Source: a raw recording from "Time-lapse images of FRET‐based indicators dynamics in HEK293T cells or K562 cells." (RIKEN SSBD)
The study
Clustered protocadherins are cell-surface adhesion proteins involved in neuronal self-recognition. Two separately transfected populations of live human HEK293T cells were mixed and imaged 24 h later by confocal microscopy, to test for FRET between protocadherins on opposing cells. The collection compares original with optimized linkers, and matched with mismatched pairs.

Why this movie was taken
It is one of several recordings of the pair with γB2 donor (mTurquoise2 in EC1) and γB2γA3 chimera acceptor (Venus in EC5; γB2 with EC2-EC3 from γA3). Both have optimized linkers and lack the intracellular domain. Top, cyan: donor, 405 nm excitation. Bottom, yellow: acceptor excited directly at 515 nm, not a FRET channel. Both panels show the same 27.6 x 7.2 µm field in one plane. 60 frames, about 1.05 s apart, 0 to 61.9 s. Between frames 10 (9.5 s) and 11 (10.6 s), a 515 nm pulse was aimed at an undrawn 2.8 µm circle, about 32% from the left and 44% from the top of each panel, to bleach Venus. Donor brightening there would indicate FRET. Images are lightly smoothed, with fixed contrast per channel and no drift or fading correction; the brightest donor pixels saturate. Temperature unknown.

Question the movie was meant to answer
Does donor signal in the targeted spot change after the acceptor-bleaching pulse, or not, for this protocadherin pair?

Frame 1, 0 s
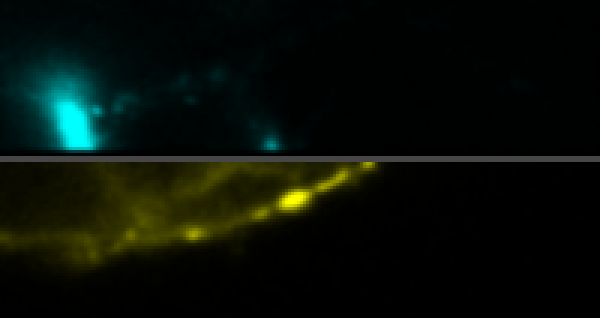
The system is two HEK293T populations meeting at a membrane, one displaying γB2 tagged with mTurquoise2 in EC1, the other a Venus-tagged γB2 chimera carrying EC2-EC3 of γA3. From other work, clustered protocadherins pair in trans as antiparallel dimers, EC1 against EC4 and EC2 against EC3, and matched proteins accumulate at contacts. That geometry should bring an EC1 donor near an EC5 acceptor. Here EC1 and EC4 still match but EC2 and EC3 do not, so stable pairing is expected to be weak or absent. Bleaching Venus would release any donor it quenches, so the donor would brighten.

This is the prebleach state. The acceptor cell carries Venus along a curving edge, probably its plasma membrane, with puncta and a fainter interior haze. The brightest Venus punctum has no obvious donor partner. Donor is concentrated in a saturated patch, perhaps an intracellular store or a dense membrane region, and in weak puncta, some near the Venus-lined edge. The target region holds a modest Venus punctum and only faint donor, so any unquenching must be read from a small signal. Proximity at this resolution does not show binding, and absent matching enrichment could also reflect low donor expression.

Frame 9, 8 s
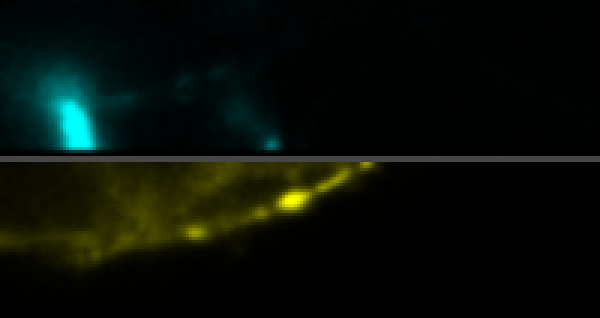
The acceptor cell holds its surface Venus in place while material in the donor cell keeps moving, all before the bleaching pulse. Venus puncta along the curving edge, including the one in the target, keep their positions, consistent with chimera in slow-moving membrane clusters. Stability does not show trans pairing, since the brightest punctum still has no clear donor partner. A smaller Venus spot on the edge, on the side of the saturated donor patch, fades, and the interior haze rearranges.

A donor punctum touching the saturated patch slides about 0.3 µm along its flank within a second and is gone by 3 s, probably a vesicle that merged with it or left the plane. Weak donor puncta in and near the target shift and dim slightly, while a diffuse donor haze builds next to the target, toward the steady lower punctum, perhaps moving membrane or vesicles. The saturated patch shrinks and the lower punctum loses about 15% of its signal, through fading or movement out of focus. Donor across the target jumps by about a fifth for a single frame near 5 s, with Venus intact. Target donor therefore varies without acceptor loss, and FRET would require a larger rise timed to the pulse that then lasts.

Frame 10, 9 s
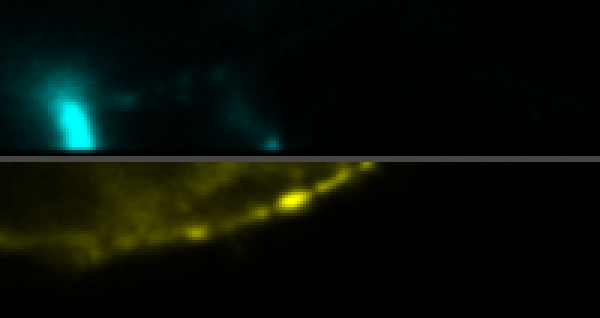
The contact is essentially unchanged over this last second, so this is the baseline against which the bleaching pulse will be judged. The acceptor cell keeps its Venus puncta fixed along the edge, including the one in the target and the brightest one beyond it. Any Venus loss in this one step is a few percent and within scatter, although the brightest punctum has lost nearly a tenth since the start, so the imaging light probably bleaches the acceptor slowly. Its interior haze is still subtly reshaped, probably by Venus-bearing vesicles or internal membranes moving through the plane.

In the donor cell, the weak mTurquoise2 puncta in the target stay faint, and the haze beside it stops building and looks slightly patchier, while the steady lower punctum holds its place. These shifts are no larger than ordinary frame-to-frame variation, which is about 7% for donor averaged over the target. With Venus still intact, low donor signal in the target cannot tell quenching from simple scarcity of donor; only a rise when Venus is lost would favour FRET.

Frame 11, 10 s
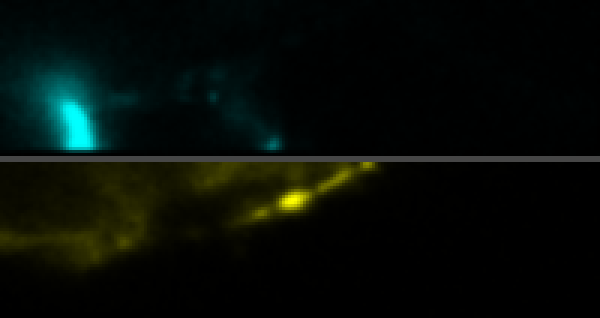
The pulse has destroyed about 84% of the Venus fluorescence in the target: the acceptor cell's punctum there and the adjoining stretch of edge nearly vanish within one frame, while the brightest punctum further along is largely spared. That localized loss fits photobleaching, with the protein presumably still in place. Nearby interior haze also loses over a third of its Venus beyond the nominal spot, perhaps from stray light or exchange of mobile chimera during the pulse.

The donor cell shows no strong matching rise. Averaged over the target, mTurquoise2 stays within its prebleach range, whereas matched γB2 pairs recorded the same way gain over a fifth in this frame. Along the former Venus edge it does rise slightly, by about a fifth of a very faint signal, barely above the highest prebleach frame. Weak unquenching, donor movement or a trace of bleached Venus that now emits like the donor, an artefact reported for YFPs but disputed (PMC3072413), could each explain that. One small donor punctum appears just outside the target's margin, on the donor side where Venus was already scarce, so a vesicle or membrane fragment entering the plane is likelier than unquenching.

This first postbleach frame therefore gives no clear sign of FRET, as expected if mismatched EC2-EC3 weakens pairing. Scarce donor could hide a small increase, however, and one frame cannot settle it.

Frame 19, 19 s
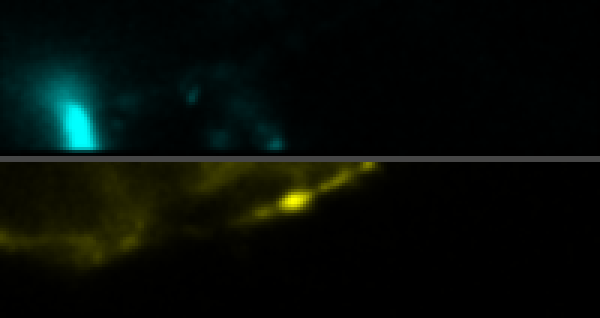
The contact stays dark for Venus while the donor cell shows, at most, a very small gain along the bleached edge. Nine seconds on, the acceptor cell's punctum in the target has not re-formed and only about 3% of the lost Venus in the target has returned, in keeping with slow surface exchange. The neighbouring smaller punctum gradually dims and softens, by about a fifth, perhaps through exchange with bleached molecules or continued imaging, while the brightest one persists.

In the donor cell, the punctum at the target's margin that appeared just after the pulse shifts toward the haze by 12 s and is lost by 14 s, supporting moving material rather than lasting unquenching. mTurquoise2 averaged over the target stays at its prebleach level. Along the former Venus edge it remains about a fifth above baseline in every frame, so that part does coincide with Venus loss and persist. It amounts to very little light, though, and a fainter rise covers the bleached interior of the acceptor cell, where no donor structure is resolved, so it does not identify trans pairing. A small punctum brightens just inside the target's donor-side rim around 19 s, while another patch enters from the donor side, well outside the target; both are probably vesicles or mobile membrane. The strong response expected of a matched pair is absent, with scarce donor limiting sensitivity.

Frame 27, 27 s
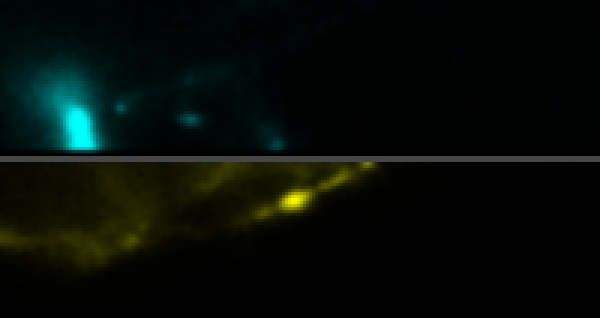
The donor cell keeps redistributing its protocadherin-bearing material, and some of it passes through the bleached contact. The mTurquoise2 patch that entered from the donor side travels about 1.5 µm toward the target in steps and pauses, then sharpens and brightens by 25 to 26 s. Stepwise movement fits a vesicle or endosome carried by motors, although mobile surface membrane is possible. Its brightening probably reflects compaction or entry into focus, because it stays on the donor side outside the target. A second, diffuse patch nearer the saturated region condenses into a small punctum at about the same time.

The donor punctum that brightened at 19 s weakens and disperses within a few seconds, supporting transient traffic over lasting unquenching. Inside the target, mTurquoise2 rises by about 30% over its prebleach level in a single step at 22 s, then eases back to a faint arc by 27 s. The haze beside the target empties over the same few seconds, so membrane shifting into the target is a likely source, though other routes are possible.

Venus stays depleted there, with little exchange from neighbouring membrane, and the brightest punctum persists. These late donor changes are therefore uncoupled from acceptor loss.

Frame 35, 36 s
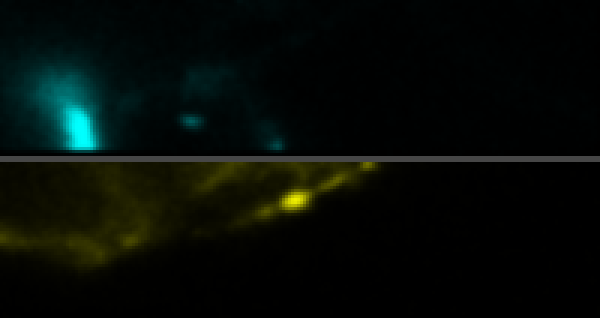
The donor cell keeps moving protocadherin-bearing material next to and through the bleached contact, still without a response that looks like FRET. The mTurquoise2 punctum just outside the target tightens and more than doubles in brightness abruptly at about 30 s, then dims and spreads again by 36 s while barely changing place. This transient is probably a vesicle passing through best focus, or briefly compacting, and then tilting or drifting out. The small punctum near the saturated region fades into weak haze by 31 s, so it was as short-lived as earlier ones.

Inside the target, the faint donor arc strengthens from about 31 s and loosens into a broader patch by 36 s, when donor across the target is roughly 35 to 40% above its prebleach level. The climb starts some 20 s after Venus was lost, takes several seconds and spreads, so membrane or vesicles moving into the plane are likelier than unquenching.

The acceptor cell shows little Venus recovery there while its brightest punctum stays put, in keeping with slow exchange.

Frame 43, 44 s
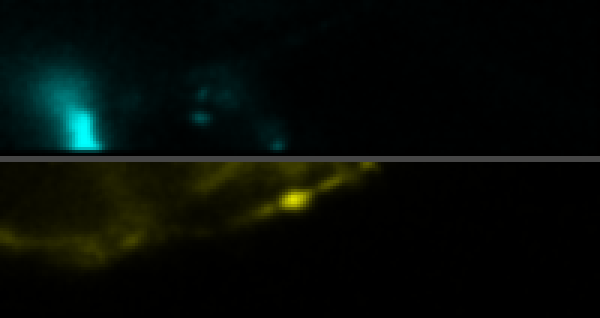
The donor cell keeps shuttling small carriers beside the bleached contact, again without a response that looks like FRET. Its mTurquoise2 punctum just outside the target sharpens at 39 to 40 s and then dims. A second, smaller punctum appears at 42 s just inside the target's donor-side rim, about 1.2 µm from the larger one. It lies closer, about 0.9 µm away, at 43 s and is back at the rim by 44 s. A small carrier that came into the plane and jiggled between the two would explain this; it was already separate when first seen, so budding from the larger punctum is not shown.

The diffuse donor patch that strengthened in the target at 36 s did not stay there. It condenses just beyond the target's edge, on the side nearer the steady lower punctum, by 39 to 41 s and weakens by 44 s, which supports moving membrane over unquenching.

The acceptor cell's edge remains largely dark in the target, with only a faint thread of Venus and less than a tenth of the lost signal back. Chimera exchange is therefore still slow more than 30 s after the pulse, and these late donor changes are poorly matched to acceptor loss.

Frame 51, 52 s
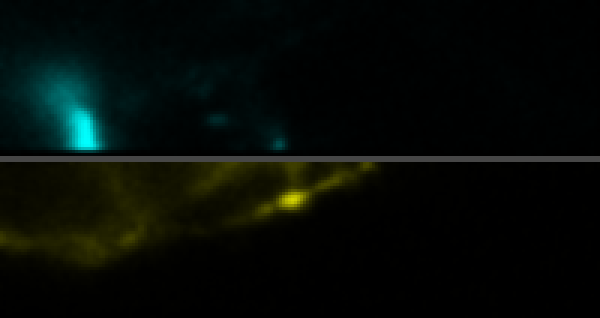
The donor cell keeps moving its protocadherin carriers past the bleached contact, and donor across the target returns close to its prebleach level, unlike lasting unquenching of the whole area. The larger mTurquoise2 punctum, just outside the target, drifts about 0.7 µm along the contact toward the steady lower punctum, then dims by 52 s. At roughly 0.1 µm/s on average, this is slow for sustained motor transport, so a tethered endosome or mobile membrane cluster seems likelier, with the dimming perhaps from focus loss or fading.

The smaller punctum fades, reappears closer to the larger one at 47 s, is back at the target's rim by 49 s and disperses by 52 s. This repeated approach and retreat gives no clear fusion, and could be one carrier shuttling or successive vesicles crossing the plane. The diffuse patch beside the target also thins, leaving only a weak excess of mTurquoise2 along the former Venus edge.

In the acceptor cell, the target edge stays largely dark more than 40 s after the pulse. A faint Venus strand still joins the interior haze to the brightest punctum, possibly a membrane fold or tubule. It was already present at the start and does not brighten over this interval, so delivery of chimera is not shown.

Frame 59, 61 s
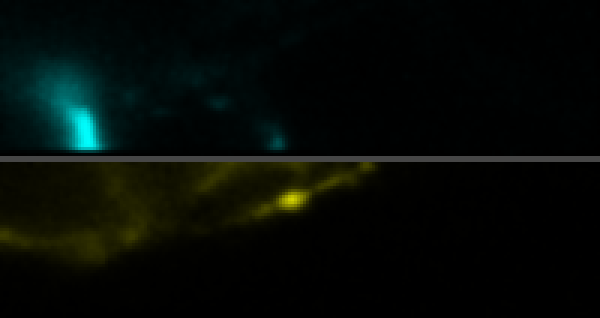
The donor cell keeps moving protocadherin carriers beside the bleached contact, and mTurquoise2 along that contact slowly strengthens rather than staying flat. Its larger punctum brightens again from 54 to 58 s, so the dimming by 52 s was mainly focus loss or compaction change rather than fading. It then shifts about 0.5 µm toward the target around 58 s and dims from 59 s, still on the donor side just outside it. Short steps between pauses fit a loosely tethered endosome, though mobile membrane remains possible. Weak donor spots also show near the saturated patch at the end.

Inside the target, mTurquoise2 along the former Venus edge climbs by roughly a quarter over these nine seconds, to well above its prebleach level. This is far too late to be unquenching by the pulse, so γB2-bearing membrane drifting into the plane or gathering at the contact is likelier. The acceptor cell's edge there remains dark about 50 s after the pulse, while its brightest punctum holds its place but has faded by nearly a third since the pulse. The Venus strand reaching that punctum weakens, giving no sign of delivery.

The only gain in step with Venus loss was a slight one along the edge. This recording therefore shows no clear FRET, consistent with mismatched EC2-EC3 impairing trans pairing, but with so little donor at the contact weak binding cannot be excluded.

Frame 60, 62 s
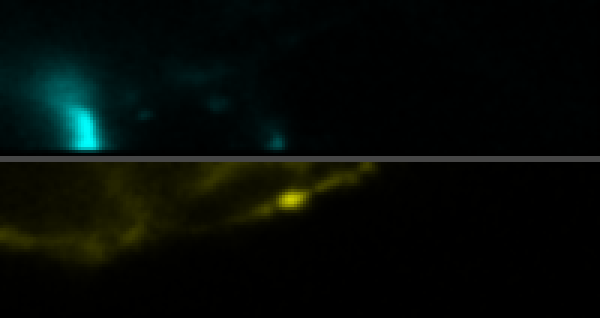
The donor cell's carriers are still moving as the recording ends, and nothing in this last second looks like a response to the pulse. Near the saturated region, a weak mTurquoise2 spot gives way within a second to a small, sharper one roughly 0.7 µm closer to that region. This could be one vesicle making a short run or two different vesicles crossing the plane; a single step cannot separate them. It lies on the donor side, outside the target, so it does not bear on FRET. The larger punctum beside the target stays dim and slightly more diffuse.

Inside the target, mTurquoise2 forms a weak arc along the former Venus edge. It is dim, but donor across the target is about a quarter above its prebleach mean and just outside its prebleach range, so the contact now holds somewhat more visible donor than at the start. That gain came late and in waves, which fits moving membrane better than unquenching. The acceptor cell's edge there shows only a barely visible Venus thread, too weak to count as recovery, while its brightest punctum stays put. The result stands: no clear FRET for this pair here, with weak binding not excluded because donor at the contact is scarce.

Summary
Two HEK293T populations display γB2 with mTurquoise2 in EC1, or a γB2 chimera with γA3 EC2-EC3 and Venus in EC5. Matched protocadherins pair in trans as antiparallel dimers in other work (PMC5106212), which should bring these tags close; mismatched EC2-EC3 should weaken pairing.

From 0 to 9.5 s, the acceptor cell held Venus puncta steady along its probable plasma membrane, one of them inside the target, while weak mTurquoise2 puncta shifted in the donor cell. By 10.6 s the pulse had removed about 84% of Venus from the target and some from the nearby interior. Donor across the target stayed within its prebleach range, with a slight rise only along the former Venus edge.

The target edge stayed largely dark to 61.9 s, suggesting slow replacement of bleached chimera. Meanwhile the donor cell moved mTurquoise2-bearing material, probably vesicles: a patch approached from 19 to 27 s, brightened near 30 s, then shifted along the contact and dimmed or brightened until the end. Donor inside the target rose in waves at 22 to 25 s and 31 to 37 s, fell back near baseline by 52 s, and crept up again at the end.

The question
Donor signal across the target did not detectably rise with acceptor bleaching, so this movie shows no clear FRET for this pair. Its mean over the ten frames after the pulse is about 4% above the ten before, within ordinary variation. In the same measurement, two matched γB2 pairs jump by about 25% in one frame and stay up, while three other recordings of this mismatched pair change by about 1% or less.

The answer is partial. Along the former Venus edge, donor does step up by about a fifth and holds for some 9 s. That is a similar percentage to the matched pairs, but of a signal about ten times weaker than theirs. The three other mismatched recordings show no consistent edge gain. A fainter rise in the bleached acceptor interior, where no donor structure is resolved, suggests bleached Venus or out-of-focus light may contribute; photobleached YFP emitting like CFP is reported but disputed (PMC3072413). Later, larger rises come too late to be unquenching. The result is consistent with impaired trans pairing but does not prove it, and weak FRET at the edge cannot be excluded.

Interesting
1. The acceptor cell keeps a bright Venus punctum without a clear donor partner, although it fades by at least a third over the movie. It could be a cis cluster, a membrane fold or a contact with unlabelled membrane. Its persistence in place is clear; its nature is not. A membrane dye, z-stacks and isolated acceptor cells would help.

2. The target regains less than a tenth of its lost Venus in about 51 s, although the chimera lacks its intracellular domain. Matched contacts also recover little, so slow recovery does not report trans pairing. Extracellular cis interactions might slow it, but a large bleached area, depleted neighbours or continued imaging could also limit recovery. Confidence is moderate for slow recovery and low for its cause. FRAP with cis-interface mutants and a membrane-anchored Venus control would test this.

3. Donor puncta move in steps beside the contact and fade in and out. They may be endosomes carrying γB2, or mobile surface clusters. In other work, the cytoplasmic domain drives much of protocadherin endolysosomal trafficking (PMC4660814), so such traffic in a protein lacking it would be notable. The movement is clear, but the compartment is unknown. Rab5 or Rab11 markers, surface-only labelling, nocodazole and fast z-stacks could distinguish these.

